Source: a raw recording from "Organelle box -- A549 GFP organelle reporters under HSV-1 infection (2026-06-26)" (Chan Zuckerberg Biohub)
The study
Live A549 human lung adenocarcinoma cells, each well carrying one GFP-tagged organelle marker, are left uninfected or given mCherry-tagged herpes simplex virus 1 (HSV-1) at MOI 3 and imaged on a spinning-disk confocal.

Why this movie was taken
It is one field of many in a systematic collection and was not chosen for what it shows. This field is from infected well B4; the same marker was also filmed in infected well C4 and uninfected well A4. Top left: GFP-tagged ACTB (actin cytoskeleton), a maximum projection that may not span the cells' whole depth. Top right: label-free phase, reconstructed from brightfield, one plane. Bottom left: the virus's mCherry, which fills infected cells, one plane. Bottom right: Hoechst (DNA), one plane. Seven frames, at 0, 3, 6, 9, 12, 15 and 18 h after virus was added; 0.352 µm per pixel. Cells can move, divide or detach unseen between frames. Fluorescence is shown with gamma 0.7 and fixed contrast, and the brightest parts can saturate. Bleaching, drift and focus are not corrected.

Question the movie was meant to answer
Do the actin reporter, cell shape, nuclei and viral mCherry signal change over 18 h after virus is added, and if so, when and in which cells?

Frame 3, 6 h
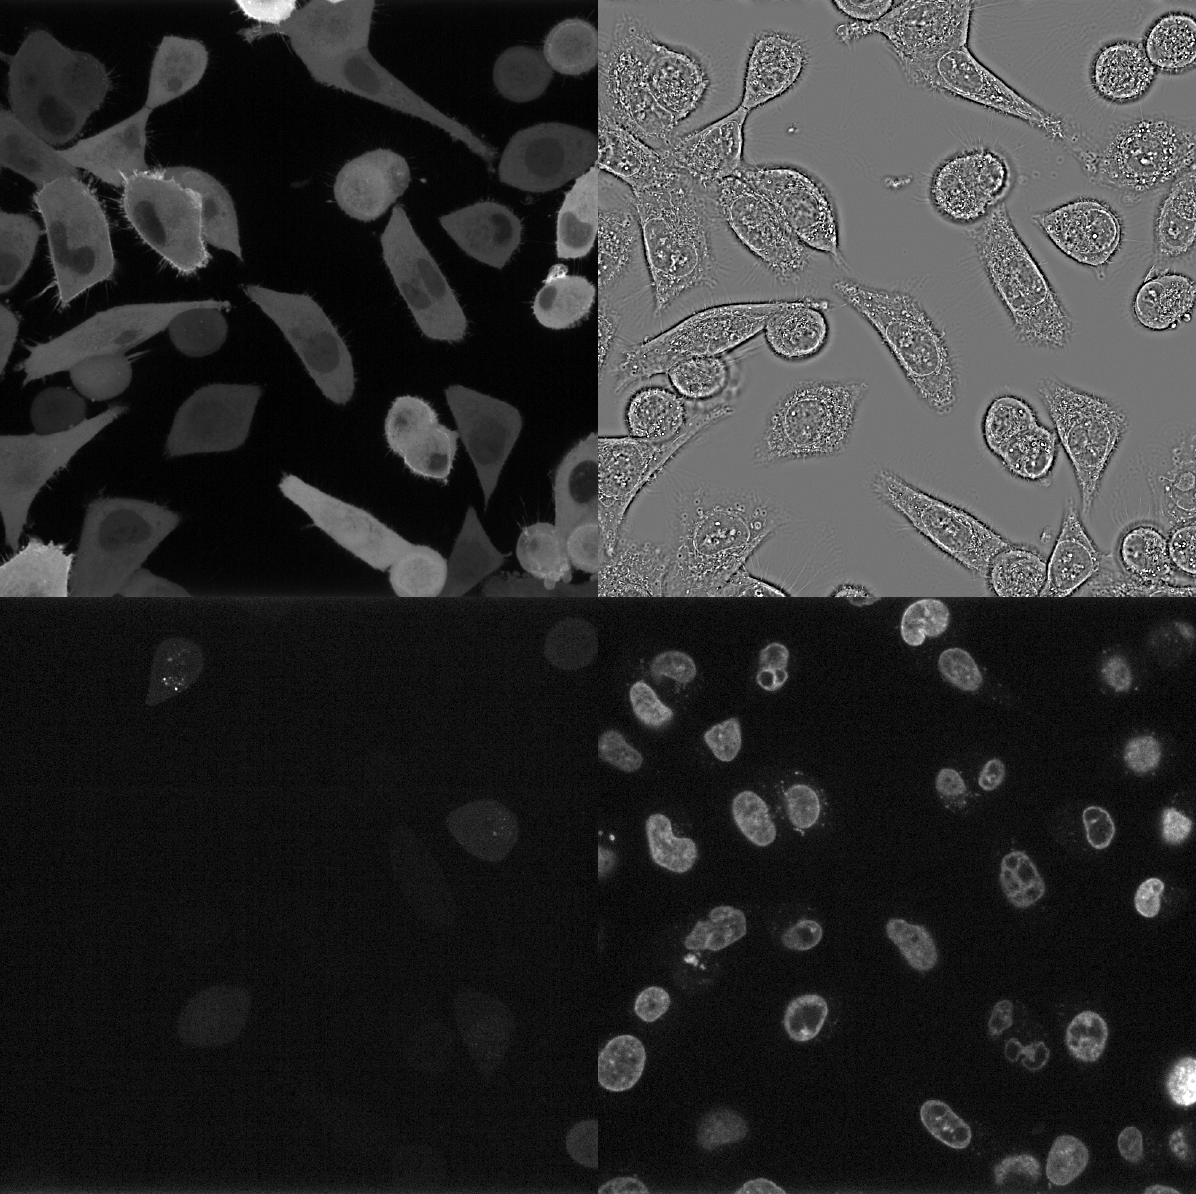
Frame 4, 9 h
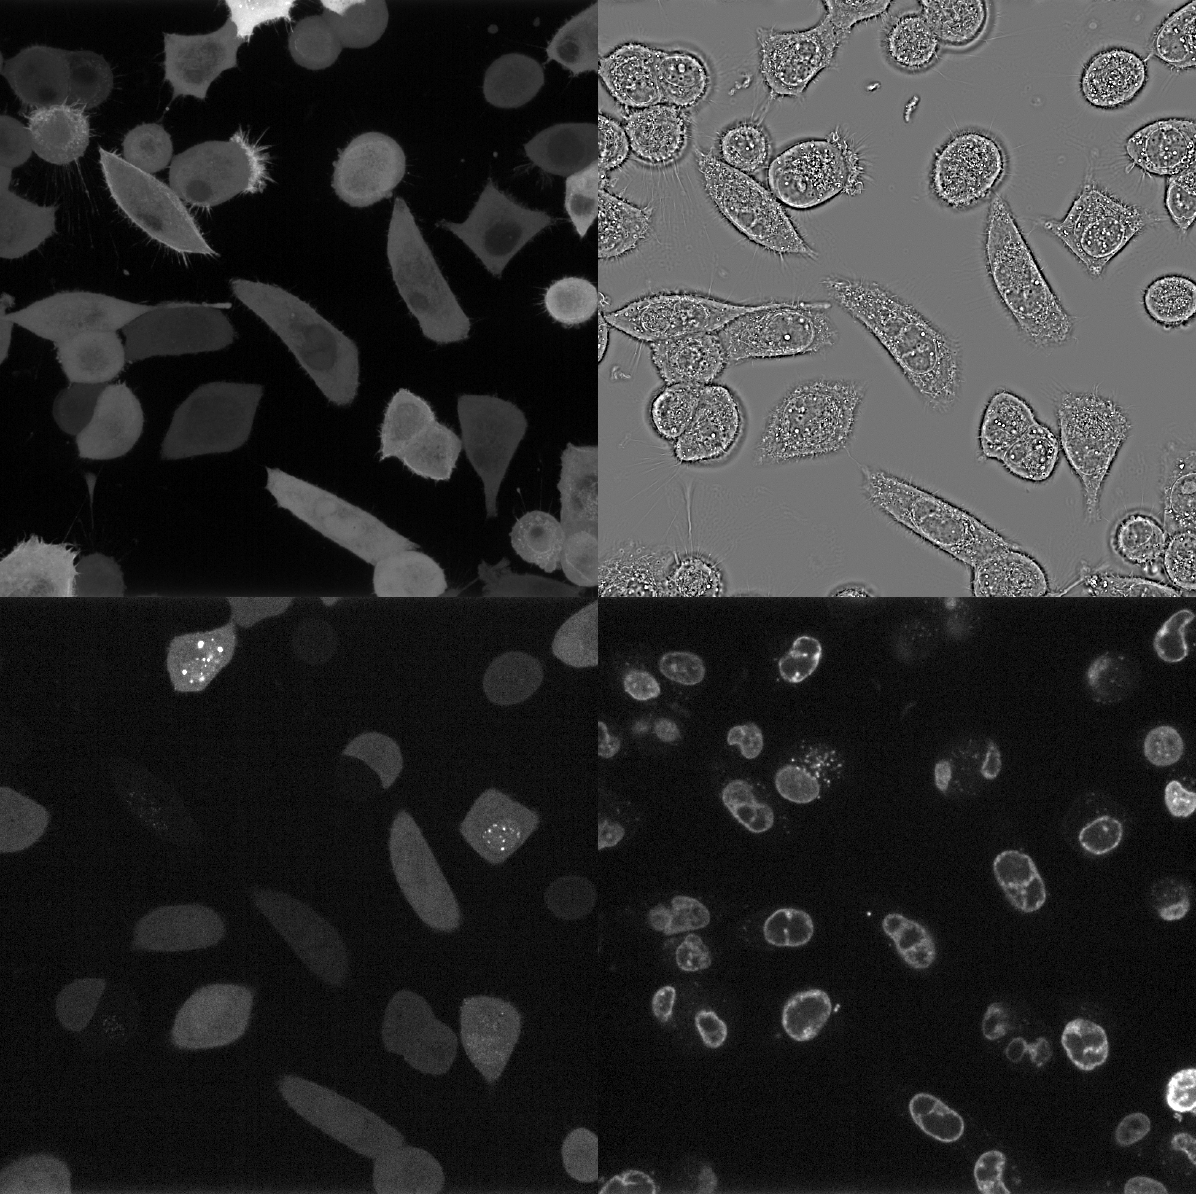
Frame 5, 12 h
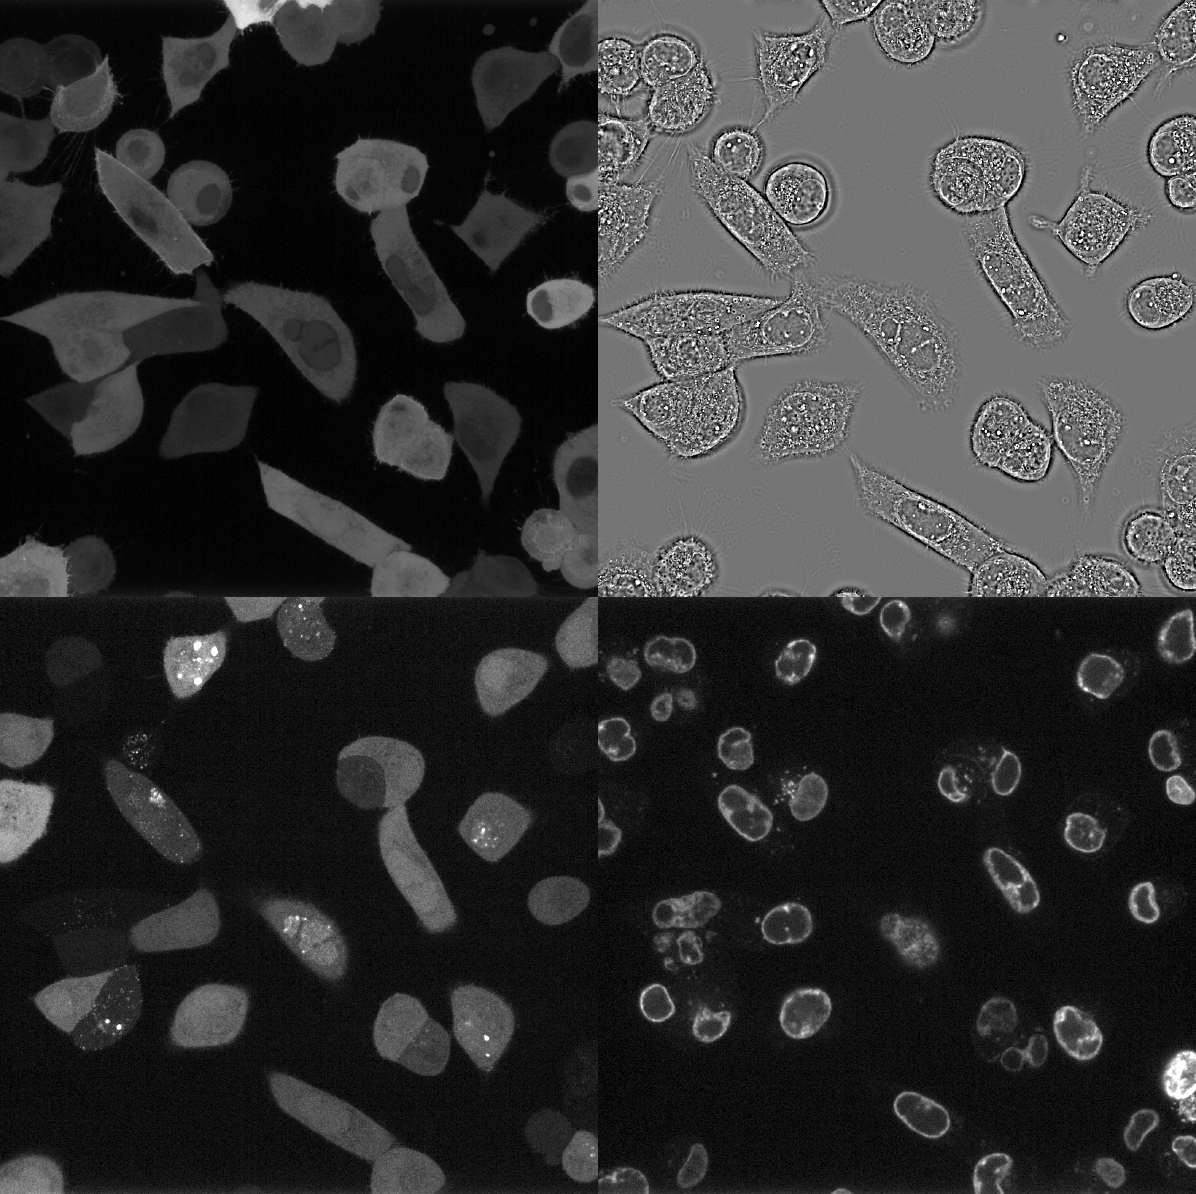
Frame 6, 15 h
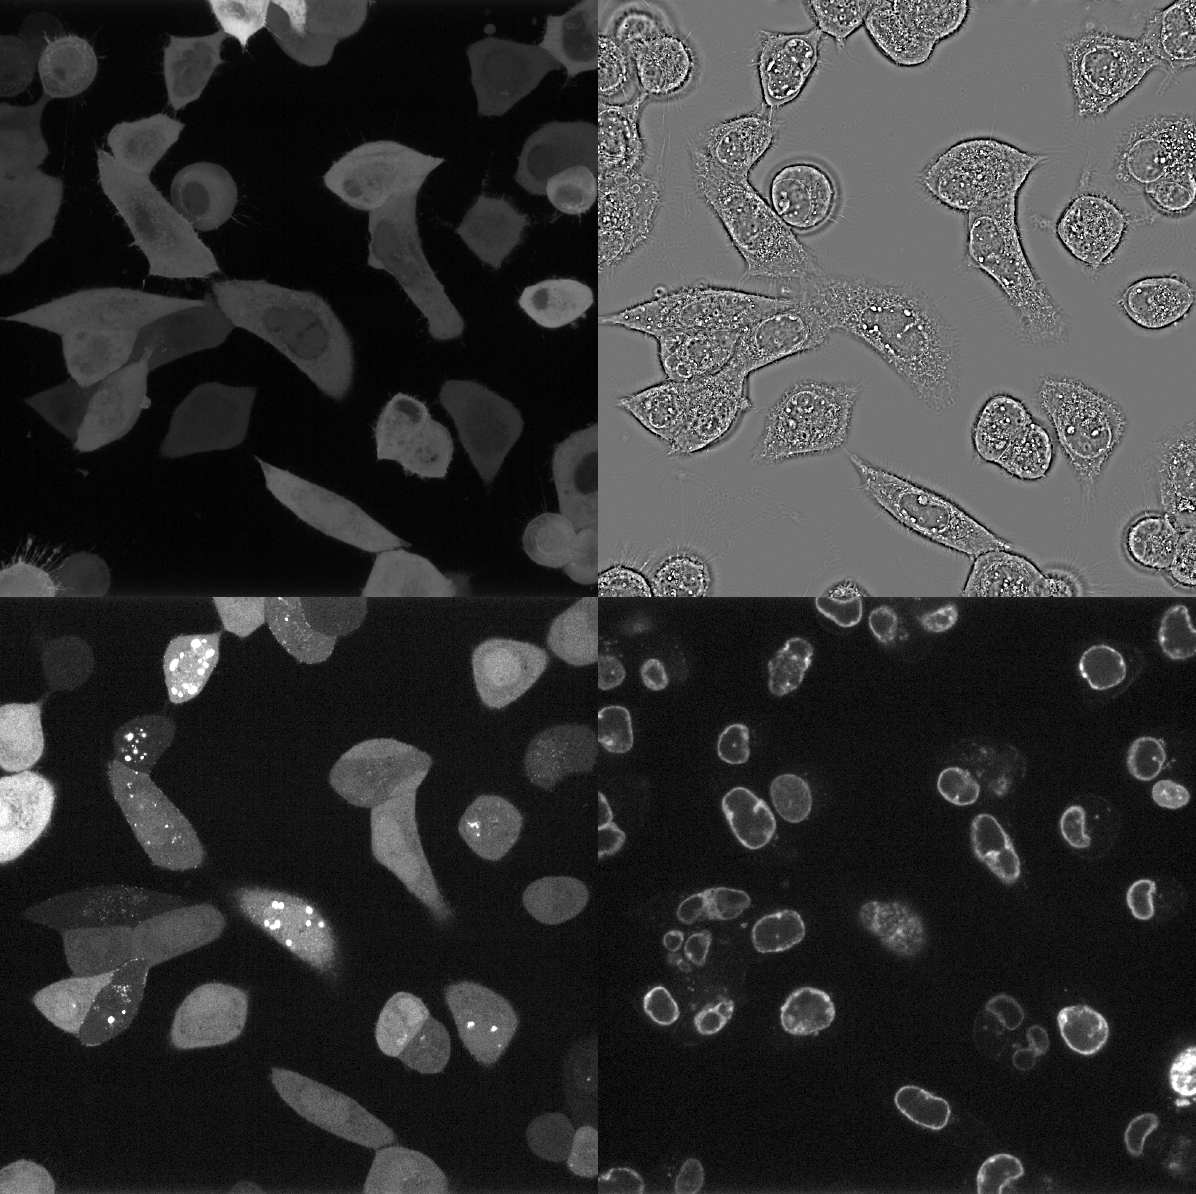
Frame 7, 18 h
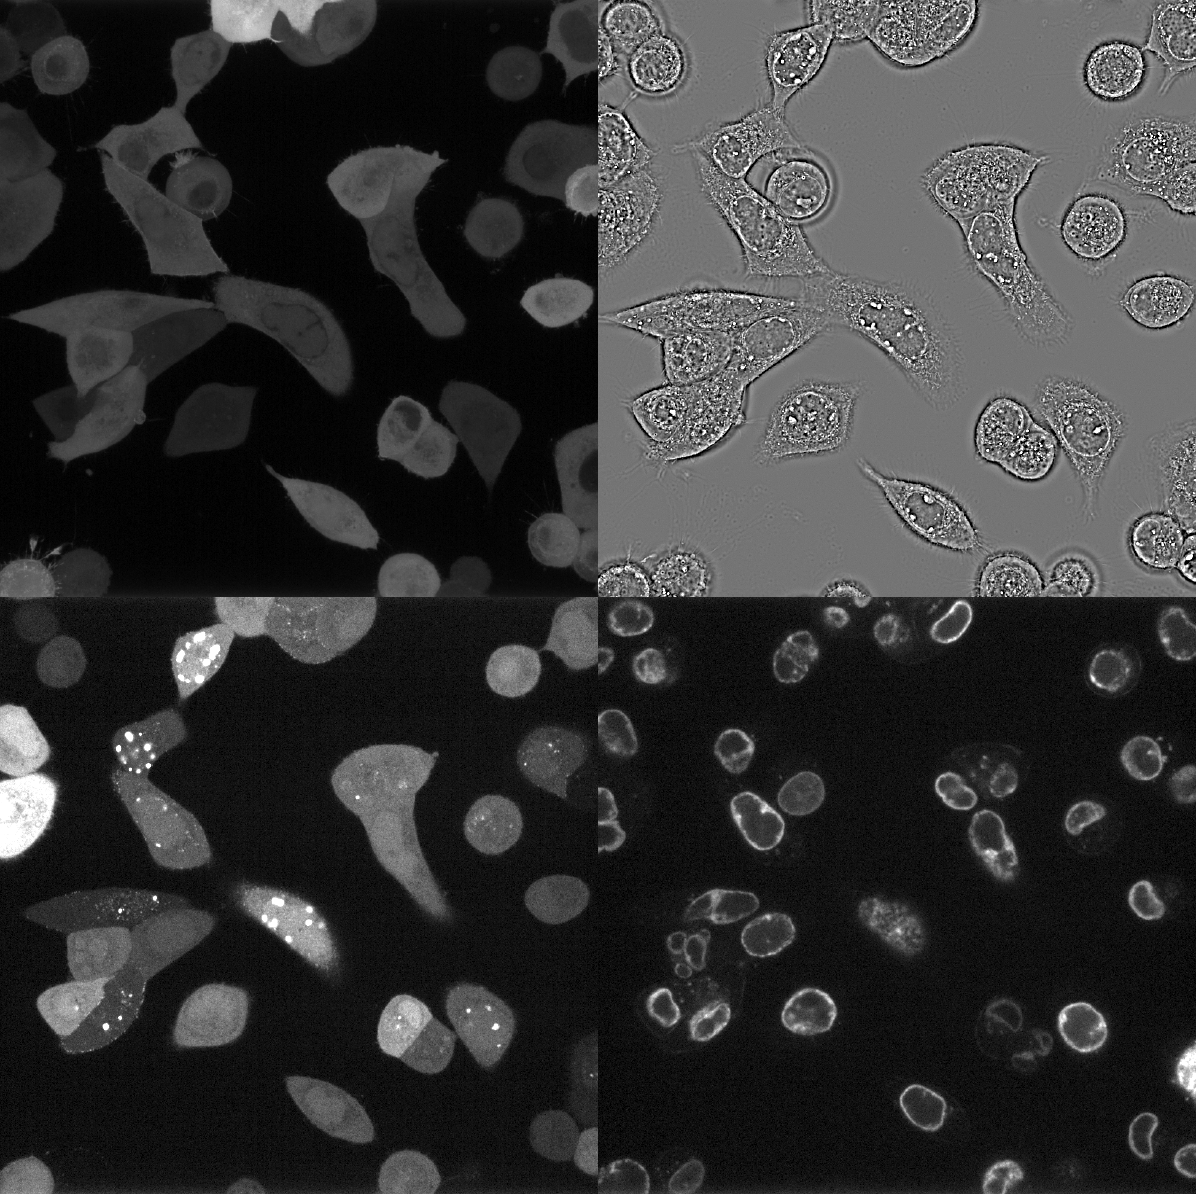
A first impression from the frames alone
MCherry bodies form in cells with little diffuse mCherry, while brighter cells can stay even. Seen: the small round cell has many fine puncta over a barely detectable haze at 12 h, then a few large globules at 15 and 18 h. The dim long cell shows a similar pattern. The pear-shaped cell has puncta as soon as its mCherry is detectable at 6 h. Cells with stronger diffuse mCherry, including left-edge cells, show few or no globules. Inference: a simple saturation threshold, with condensation above one total concentration shared by all cells, does not explain this. A cell-specific partner, viral product, infection stage or degradation state may nucleate the bodies and deplete the diffuse pool. The fusion or carrier of the tag is unspecified. Single planes and display saturation could hide bodies in bright cells.

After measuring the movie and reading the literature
Viral red bodies form inside some nuclei only
In cells infected with a red-tagged herpesvirus, some nuclei gather bright red globules while the cell is still faintly red, whereas some redder cells show no comparable globules in the imaged plane; the likely but untested reason is that the tag sits on a viral capsid protein that clumps in only some cells.

An HSV-1 strain that makes infected A549 cells red does not label them alike. Many fill evenly; others gather bright globules, sometimes while the rest of the cell is barely above background. In the named cells the first reader saw this correctly. The small round cell goes from fine puncta at a diffuse level of 5 (12 h) to ten bodies at 44 (18 h), while a diamond-shaped neighbour reaches 79 without one. The left-edge cells were unsaturated and clear at 12 h, but unreadable by 18 h. Strict bodies rose from 3 of 27 positive nuclei at 6 h to 52 of 118 at 18 h over four infected fields in two wells; none appeared in one uninfected movie or before 6 h.

Two corrections matter. First, the large globules inspected sit within nuclei whose DNA is pushed to the rim, which disfavours lysosomes or p62 deposits. Fine cytoplasmic and border puncta are a second class, and two fields have more bright pixels outside nuclei than inside. Second, bodies are not typical of dim cells: body-bearing nuclei are on average brighter.

Can one mCherry threshold explain the pattern? Not a sharp one: across four detectors the best cut-off misclassifies 13 to 24 of 45 tracked cells. But the contrast depends on the detector. With prominent bodies, 13 of 21 body-free cells exceed the median onset level; with faint ones included, 1 of 7 does. So bright cells lack prominent bodies rather than proven to lack all, in one plane; bodies above or below it are invisible. Depletion of the diffuse pool is not supported: nuclear signal rose in 19 of 21 tracks after onset, though blur may contribute.

The cause is untested. The best inference is that mCherry is fused to a capsid protein, probably VP26. Tagged VP26 aggregates in a growing fraction of nuclei, depending on tag, cell type and stage, and needs VP5 with VP22a or VP19C for nuclear import (PMC3432071). A VP26-mCherry strain has been imaged live beside Hoechst (PMC8673650). The record names no fusion. Infection stage, mixed stock and the single plane remain rivals, and coincidence with phase-bright granules was inconclusive.

Single-plane sampling, threshold choice and display saturation could produce part of the even/body split, but not the globules themselves. GFP's maximum projection does not affect mCherry. What is left as new is modest: a live per-cell comparison of body onset with diffuse level, not found in the papers read. Strain identity, VP5 staining and mCherry z-stacks would decide it.

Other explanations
1. Infection stage alone (bodies follow expression onset after a delay): about 40% as a main driver, overlapping the best explanation. For: frequency rises with time; body nuclei are brighter. Against: onset at frames 3/4/5/6/7 overlaps (with bodies 4/14/6/1/0; never 1/13/2/2/2) and lags run 0-9 h.
2. Concentration-dependent condensation with a loose or cell-specific threshold: about 25%. For: AUC above 0.5 with every detector. Against a sharp threshold: 13-24 of 45 cells misclassified.
3. Detection, blur or single plane: about 25% that it accounts for much of the even/body split. For: lenient detector leaves only 7 of 45 tracks body-free; out-of-plane bodies are invisible. Against: injected bodies recovered, left-edge cells unsaturated and clear at 12 h. It cannot create the globules seen.
4. Mixed virus stock, or fusion cleaved to free mCherry in some cells: about 10-15%; untested.
5. Lysosomal or p62-type deposits: below 5% for globules within the Hoechst outline, though without z-stacks overlap above or below a nucleus is possible; not excluded for cytoplasmic puncta.
6. Bleed-through: unlikely; at bodies GFP ratio 1.00, Hoechst ratio 0.98.

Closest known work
PMC3432071 (opened), the nearest. Same: HSV-1 VP26 fusions form nuclear aggregates in a fraction of nuclei, rising with time (GFP-VP26: 25% at 6 h, 70% at 10 h in Vero), dependent on tag, cell type and stage, with cytoplasmic capsid dots. The captions of Figs 3-6 suggest similar images and a time course. Differs: time course in fixed Vero cells; no per-cell diffuse level or onset in the passages read.
PMC8673650 (opened). Same: HSV-1 VP26-mCherry, Hoechst, live spinning disk, marginalised chromatin. Differs: Vero, single capsid motion, no globule or diffuse-level comparison in the passages read.
PMC12716837 (opened): eYFP-VP26 capsid puncta and unequal cell progression; no diffuse-versus-body measure in the passages read.
PMC6570482 (opened): single-cell HSV-1 heterogeneity; nothing on capsid-tag bodies in the passages read.
PMC2913958, PMC12153267, PMC5671993, PMC8924372 (openings from search only): VP26 mutation and nuclear aggregation; late-protein heterogeneity; onset spread over 3 h; HCMV UL112-113 phase separation.
Left as new: only the live per-cell comparison of body onset with the diffuse level.

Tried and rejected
- Bodies preferentially in dim cells: rejected.
- Diffuse pool clamped or depleted: not seen.
- Bodies coincide with phase-bright granules: visual impression in a few cells, but pooled contrast at nominal alignment nil (z 0.04); with a fitted 3 px shift z 0.26, split-half p 0.054 and 0.39. Unproved.
- My earlier sum of strict body counts was wrong; the corrected values are given.
- Automatic watershed of touching cells had errors, so nuclei and rings were used. Edge cells were excluded, and checked by hand only in main. Links over five frames (45 cells) were made by distance and area, not all inspected.
- A first robustness run gave no output; the repeat is a check.
- Pooled p values treat nuclei as independent; they are not. Per-field AUCs were mostly not significant.

